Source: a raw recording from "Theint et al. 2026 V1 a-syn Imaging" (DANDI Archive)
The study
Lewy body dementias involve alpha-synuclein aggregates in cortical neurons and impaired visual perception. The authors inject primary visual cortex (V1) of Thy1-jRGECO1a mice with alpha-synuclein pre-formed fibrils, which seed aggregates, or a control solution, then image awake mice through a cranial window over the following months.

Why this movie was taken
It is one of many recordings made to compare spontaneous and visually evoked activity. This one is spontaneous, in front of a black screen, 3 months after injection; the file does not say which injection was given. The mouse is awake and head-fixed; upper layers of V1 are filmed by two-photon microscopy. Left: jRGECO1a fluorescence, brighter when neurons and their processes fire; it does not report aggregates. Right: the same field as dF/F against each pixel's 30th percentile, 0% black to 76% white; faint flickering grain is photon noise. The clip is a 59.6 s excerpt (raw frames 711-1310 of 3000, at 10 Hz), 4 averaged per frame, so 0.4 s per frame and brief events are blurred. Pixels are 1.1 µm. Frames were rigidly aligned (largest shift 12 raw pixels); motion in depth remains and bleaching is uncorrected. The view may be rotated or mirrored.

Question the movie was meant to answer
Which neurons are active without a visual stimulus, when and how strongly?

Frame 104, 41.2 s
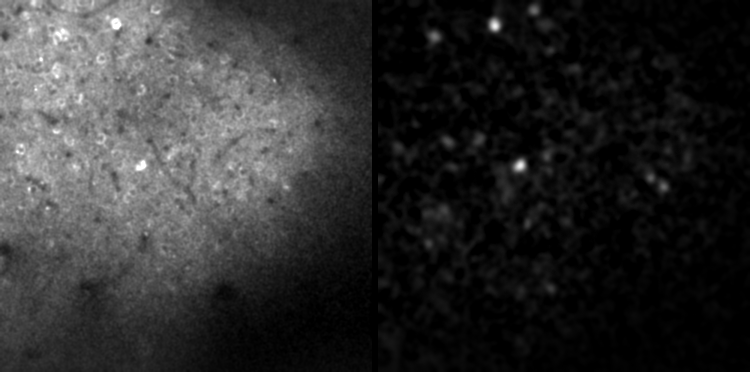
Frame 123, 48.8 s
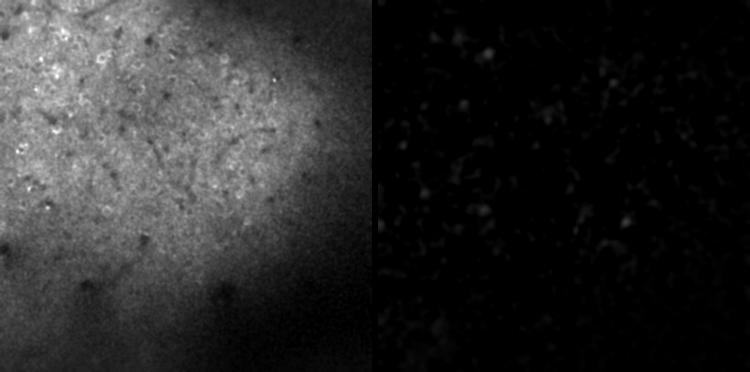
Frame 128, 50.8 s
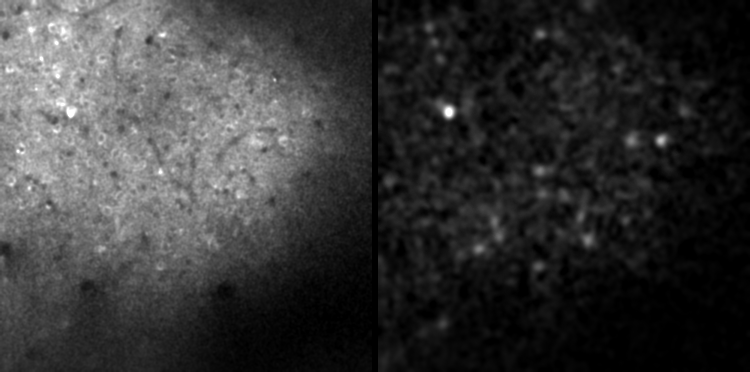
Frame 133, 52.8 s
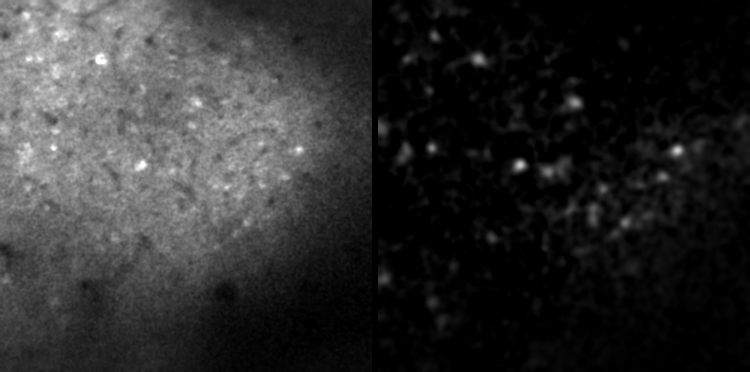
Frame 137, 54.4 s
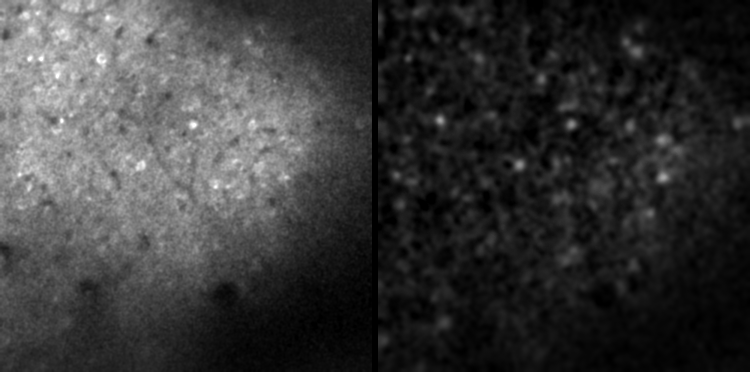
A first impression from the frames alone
Field-wide collapse of neuropil calcium and a one-second rebound while calcium-insensitive spots keep their brightness. Seen: from 47.2 s the neuropil darkens almost everywhere. At 49.2-50.0 s almost no cell or process is above baseline, yet rings and compact bright spots remain visible in raw fluorescence. By 50.8 s the haze and several cells return. The notes measured a fall of 13-15% below the usual level and a rebound of about 20%. Established: this sensor clears in a few tenths of a second, so falls this fast are possible if spiking and synaptic input pause together. Inference: the network has a tonic background that can switch off and on again, like a synchronized down-type state in a quiet awake mouse. The low state matters because it sets the apparent baseline for every other event.

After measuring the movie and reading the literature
Brief field-wide dimming in awake visual cortex
In one awake mouse the background glow of visual cortex dropped about 12-16% twice within three seconds, during an already quiet spell, and came back with a burst of active cells; nine similar dips in a second mouse look like real pauses in activity, but in the first movie a dip in laser power cannot be firmly ruled out.

What could not be tested comes first: there is no LFP, pupil, running or laser-power record in the files, and no second fluorophore, so neither a down state nor a laser dip can be settled directly in this movie.

Background fluorescence of the neuropil does fall. Relative to the clip median it steps from 0.98 to 0.88 at 47.2 s, recovers to 0.97 at 48.4 s, sinks to 0.84 at 50.0 s and reaches 1.06 by 50.8 s. That makes two troughs, not one collapse. Focus was as good as anywhere in the clip, and motion began only afterwards.

The contrast with steady spots is weak. Across the first fall 142 of 245 compact spots dimmed less than their surround, across the second 157 of 247, and the median differences, 0.008 and 0.016, lie within the spread of ordinary frame pairs. A few bright spots are stable, as expected of this sensor's lysosomal accumulations, which are bright and respond less, but none was shown to be insensitive. 

Somatic firing does not fall with the neuropil either. Only 0-2 cells were active just before each fall and 0-1 during it. The falls happened inside a spell that was already quiet, and ended with 11 cells starting together. Over the clip, neuropil level follows somatic onsets (rho 0.62). A lull in synaptic input fits, but so would a dip of about 10% in laser power during a quiet spell.

A second mouse supports the biological reading. In mouse 758, active cells drop in 9 of 9 dips, spots dim less than surround in 9 of 9 (8 of 9 beyond the ordinary-pair spread), and spot light above surround exceeds the gain prediction beyond that spread in 9 of 9. Three further movies have weaker dips, not separately tested across each fall, and in mouse 901 brighter structures dimmed more, against this reading; mouse 973 has none. 

Seen: two field-wide falls in 693 and nine in 758. Inferred: that those in 693 share the cause of those in 758, at about 65%. Untested: a switchable tonic state and any link to arousal or to fibrils. The sensor's half-decay in these mice, 110-180 ms, permits such speed. Smaller dips look the same in kind.

Up/down transitions in quiet wakefulness are known from patch recording, and neuropil calcium reports up and down states under anaesthesia (PMC9950142). What remains new is only an optical example in awake V1. The source paper could not be opened. The practical lesson is modest: a few low frames can lower the apparent baseline, and the black dF/F panel overstates silence because it clips all values below baseline.

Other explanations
1. Laser-power or detection-gain dip, about 25% in the main movie. For: nearly equal fractional fall of dark, neuropil and bright classes (0.901, 0.899, 0.908, brightest 0.923 in trough 1); same fall in the dim top-right corner (0.85 at f126); vessel and bright contrast also fall; no soma change at either step; spot test within null; class ratios barely differ from simulated gain (brightest 0.899 versus 0.891). Against: pooled spot light above surround 0.97-0.98 where gain predicts 0.89-0.90, although the null is wide (-0.16 to +0.31); rebound with 11 onsets. The noise test (0.94-1.0 of usual) cannot exclude laser power. 
2. Axial displacement, about 3%: best structural match falls in the troughs. 
3. Haemodynamic occlusion, about 5%: reported locomotion-linked GFP change is about 1%, against 10% in one 0.4 s frame here. 
4. Lower tail of ordinary fluctuation rather than a separate state (a form of the real-lull reading): deepest value is 3.5 robust SD, and ordinary dips show the same class ordering. Not excluded. 
5. Alpha-synuclein effect: untestable, group not given.

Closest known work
Nearest, PMC9950142 (passages opened): two-photon plus LFP in Thy1-GCaMP6f mouse somatosensory L2/3; neuropil calcium follows LFP and reports up/down states. Same: neuropil falls as a low-state readout. Differs: isoflurane, area, sensor; it says extension to awake states is still needed. Left as new: only isolated optical examples in awake V1 with a red sensor, without LFP. 
PMC5444901 (passages): frequent up/down transitions by patch recording in quiet wakefulness; electrophysiology. 
PMC5519560 (passages): coherent V1 neuropil in quiet wakefulness; visual stimulation, no pauses in passages read. 
PMC9722264 (passages): persistent versus slow-wave activity with silent periods, similar activity said to occur in awake rest; mostly anaesthesia. 
PMC10089924 (passages): arousal and synchrony in awake V1; astrocyte focus. 
PMC4846379, PMC6181368 (passages): sensor kinetics and lysosomal puncta. PMC12119086 (passages): occlusion size.

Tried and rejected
Focus loss rejected. Bleaching: -4.6% per minute with full recovery. Clipping: bottom-right corner lies near the display floor and brightest class near the ceiling; neither used as key evidence. 
Processing: averaging 4 raw frames cannot create a fall, but blurs onset and could hide a one-frame cut; rigid alignment shifted little here; the left panel has fixed contrast, so the fall is not a display effect. The black right panel partly is: it clips everything below each pixel's 30th percentile, so it exaggerates 'nothing active'. The 60 s excerpt gives no event rate. 
My own first argument withdrawn: comparing low frames with ordinary frames (0.75 active cells versus 5.6 after simulated gain) does not test the falls in the main movie, since cells were already quiet just before.

